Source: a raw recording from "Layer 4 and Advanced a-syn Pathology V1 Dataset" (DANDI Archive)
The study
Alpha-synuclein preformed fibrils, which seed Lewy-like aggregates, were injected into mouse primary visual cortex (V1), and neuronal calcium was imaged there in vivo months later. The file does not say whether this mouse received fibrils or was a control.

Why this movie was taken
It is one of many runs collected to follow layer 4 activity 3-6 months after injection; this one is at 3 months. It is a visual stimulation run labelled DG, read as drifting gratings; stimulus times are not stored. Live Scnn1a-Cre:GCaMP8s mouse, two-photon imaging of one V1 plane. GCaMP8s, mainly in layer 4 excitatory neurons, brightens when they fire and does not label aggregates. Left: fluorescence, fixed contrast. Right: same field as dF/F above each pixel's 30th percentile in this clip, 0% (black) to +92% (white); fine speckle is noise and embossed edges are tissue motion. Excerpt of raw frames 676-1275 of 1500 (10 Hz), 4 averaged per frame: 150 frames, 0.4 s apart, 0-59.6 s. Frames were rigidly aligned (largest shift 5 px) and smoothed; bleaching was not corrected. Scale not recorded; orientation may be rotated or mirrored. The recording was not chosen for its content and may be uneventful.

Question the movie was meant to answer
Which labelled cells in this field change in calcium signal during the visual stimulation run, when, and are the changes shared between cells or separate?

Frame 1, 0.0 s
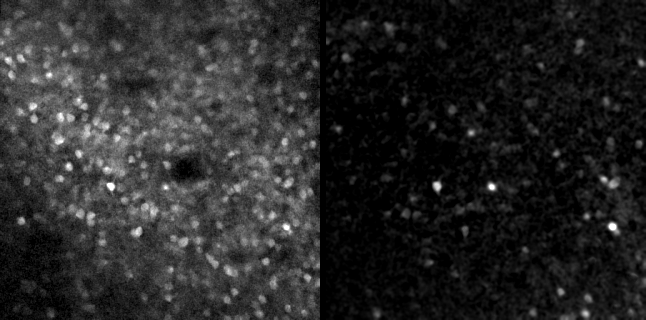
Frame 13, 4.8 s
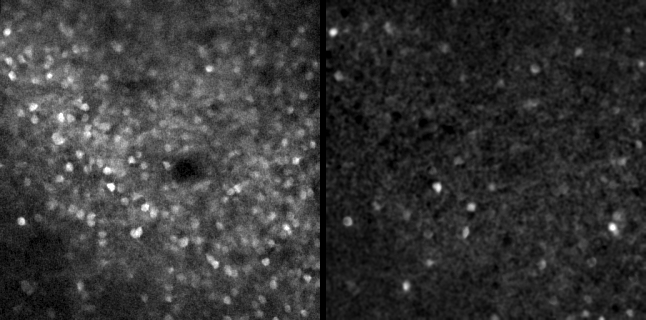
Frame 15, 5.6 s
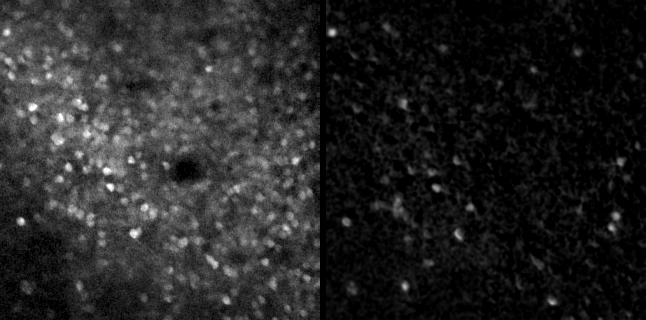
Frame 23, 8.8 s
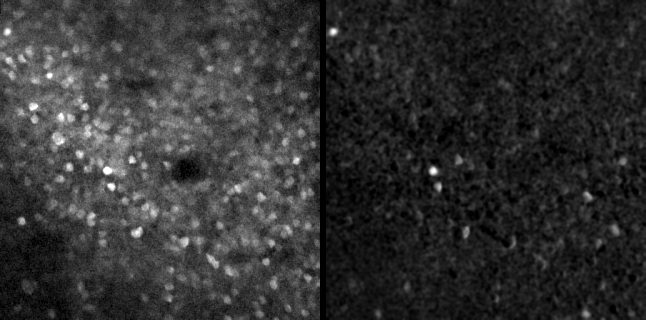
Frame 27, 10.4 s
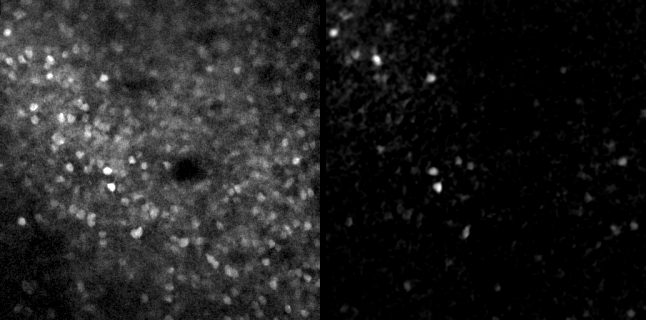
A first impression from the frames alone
Field-wide haze keeps a ~4 s beat that somatic onsets do not visibly follow. The haze lifts near 0.4-0.8, 4.8, 8.8, 12.4-12.8, 16.8, 20.4, 28.8, 32.4-32.8, 36.8, 40.8, 44.4, 49.2, 52.8 and 56.8 s. The notes found no preferred phase for 58 clear somatic onsets. Neuropil responding to gratings more reliably than single somata is known from layer 2/3. Near-complete decoupling in a layer 4-enriched population would be less expected. The haze may pool subthreshold or axonal/dendritic signals, or many small somatic responses too weak to pick by eye. The lifts at 4.8 and 16.8 s look rather even and reach the sparsely labelled lower-left corner, so additive stimulus light remains a real rival.

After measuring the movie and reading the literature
A 4-second brightness beat is partly even light
In this movie the whole image brightens every 4 seconds, but at least about half of that beat is the same brief lift everywhere, even inside a blood vessel in all 15 cycles, as leaking screen light would give, and about 1 in 10 cell bodies (19 of 198) also keep to the cycle.

When a mouse views repeating gratings, two things can brighten a two-photon image on each cycle: neurons, and the screen itself. The first reader saw the haze lift about every 4 s while clear somatic events seemed not to follow. The decisive tests, a stimulus log or blank-screen run, cannot be run here.

The beat is real: a sharp peak at exactly 0.25 Hz, about 50 times neighbouring frequencies, and the top peak in four of five other movies. Averaging, alignment and excerpting would not create it.

It is not local neuropil alone. The lumen of a vessel, which holds no labelled cells, peaks with the beat in 15 of 15 cycles. Some tissue light always spills into a lumen, so non-locked fluctuations serve as the yardstick: the lumen follows those at 0.37 of tissue gain but the beat at 0.72, and the gap remains against the adjacent ring. The lift is not equal everywhere, 15 units in the lumen and 20.6 in tissue, so tissue contributes too. The even part is a brief pulse of 11.5 units, whose size varies hardly more than noise predicts (CV 0.22 versus 0.19). Removing it leaves a weak, variable tissue beat. Stray screen light is the simplest cause, but this is inferred. A broad out-of-focus neural response remains a serious rival: the other movies beat without so constant a pulse, although two (other3, other6) show a milder rise in dark-region gain.

Complete decoupling of somata is not supported. Pooled large onsets show no secure common phase (81 events, R 0.155, p about 0.2). Yet cell by cell, after removing haze and pulse, 19 of 198 somata keep to the cycle against 4 of 198 sham discs, and 19 of 25 cells chosen on half the trials agree with the other half. Control periods gave 0-2 cells. Against this, the median cell shows no repeatable fold (r -0.01), none of 198 survives a stricter regression that also removes true locking, and 14 of the 19 peak at the pulse's edges, so some may be residue. The fair statement is that a minority of somata follow, at mixed phases; most show no detectable locking in 15 cycles. In the same mouse at 5 months, pooled large onsets are strongly locked (R 0.34).

Nearest in print is PMC5519560: layer 2/3 neuropil more reliable than somata during gratings. PMC6971207 reports a layer 4 neuropil-soma dissociation in another setting. The record reports neither. What is left is practical: this session needs the even pulse subtracted before any neuropil claim.

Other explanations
1) Out-of-focus neural response, coherent over a broad superficial volume and so filling the lumen evenly: about 28%. For: in the other five movies dark-region and tissue trial gains co-vary (r 0.88-0.97); GCaMP8s is fast; a field-wide response would raise lumen gain more than local activity does. Against: near-constant size over 15 cycles, and lumen gain still doubled relative to the adjacent ring. 2) Local neuropil only, the reader's framing: about 3%; predicts equal locked and non-locked lumen gain (0.72 vs 0.37). 3) Laser or gain fluctuation: about 1%; would scale with brightness. 4) Locked motion or defocus: about 2%; shifts and image correlation show no fold, though focus slope follows haze. 5) Locked somata being leftover haze: partly possible, since 8 and 6 of the 19 peak at the edges of the pulse; sham discs (4/198) argue against it as the whole answer.

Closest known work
Nearest opened: PMC5519560 (passages). Layer 2/3 V1 neuropil responds to moving gratings more reliably than nearby somata (Fano factors 5-20 times smaller), and lumen signal gauges contamination. Same: grating-driven neuropil more regular than cells. Differs: layer 2/3, OGB/GCaMP6s, no additive pulse. PMC6971207 (passages): in Scnn1a-Cre layer 4, somatic and presumptive neuropil responses change oppositely with familiarity. Differs: one-photon endoscope, phase-reversing gratings, learning over days. Abstract only: PMC9041195, crosstalk between stimulation light and two-photon detection, closest to the artefact; PMC8643497, cortical dysfunction after striatal alpha-synuclein seeding. Left as new: no biological claim, only that this session needs an offset correction.

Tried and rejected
Row-step search for light switching mid-scan: at most 1.4 units, no consistent row, uninformative after 4-frame averaging. Plain lumen mean: biased by black clipping (42-59% of pixels), so 75th percentile and censored fit used. Pooled onset tests: result depends on neuropil coefficient and threshold, inconclusive. Regressing out the shifted haze waveform: leaves 0/198 locked cells, but cannot separate true locking from haze. PROCESSING: 4-frame averaging blurs pulse edges and hides row banding but cannot create a 4 s beat; rigid alignment would not brighten a lumen; the fixed contrast clips dark pixels, which reduces the lumen pulse; the 60 s excerpt gives only 15 cycles, so tuning and rare cells are undersampled; dark level is an estimate and the gain ratios do not use it.

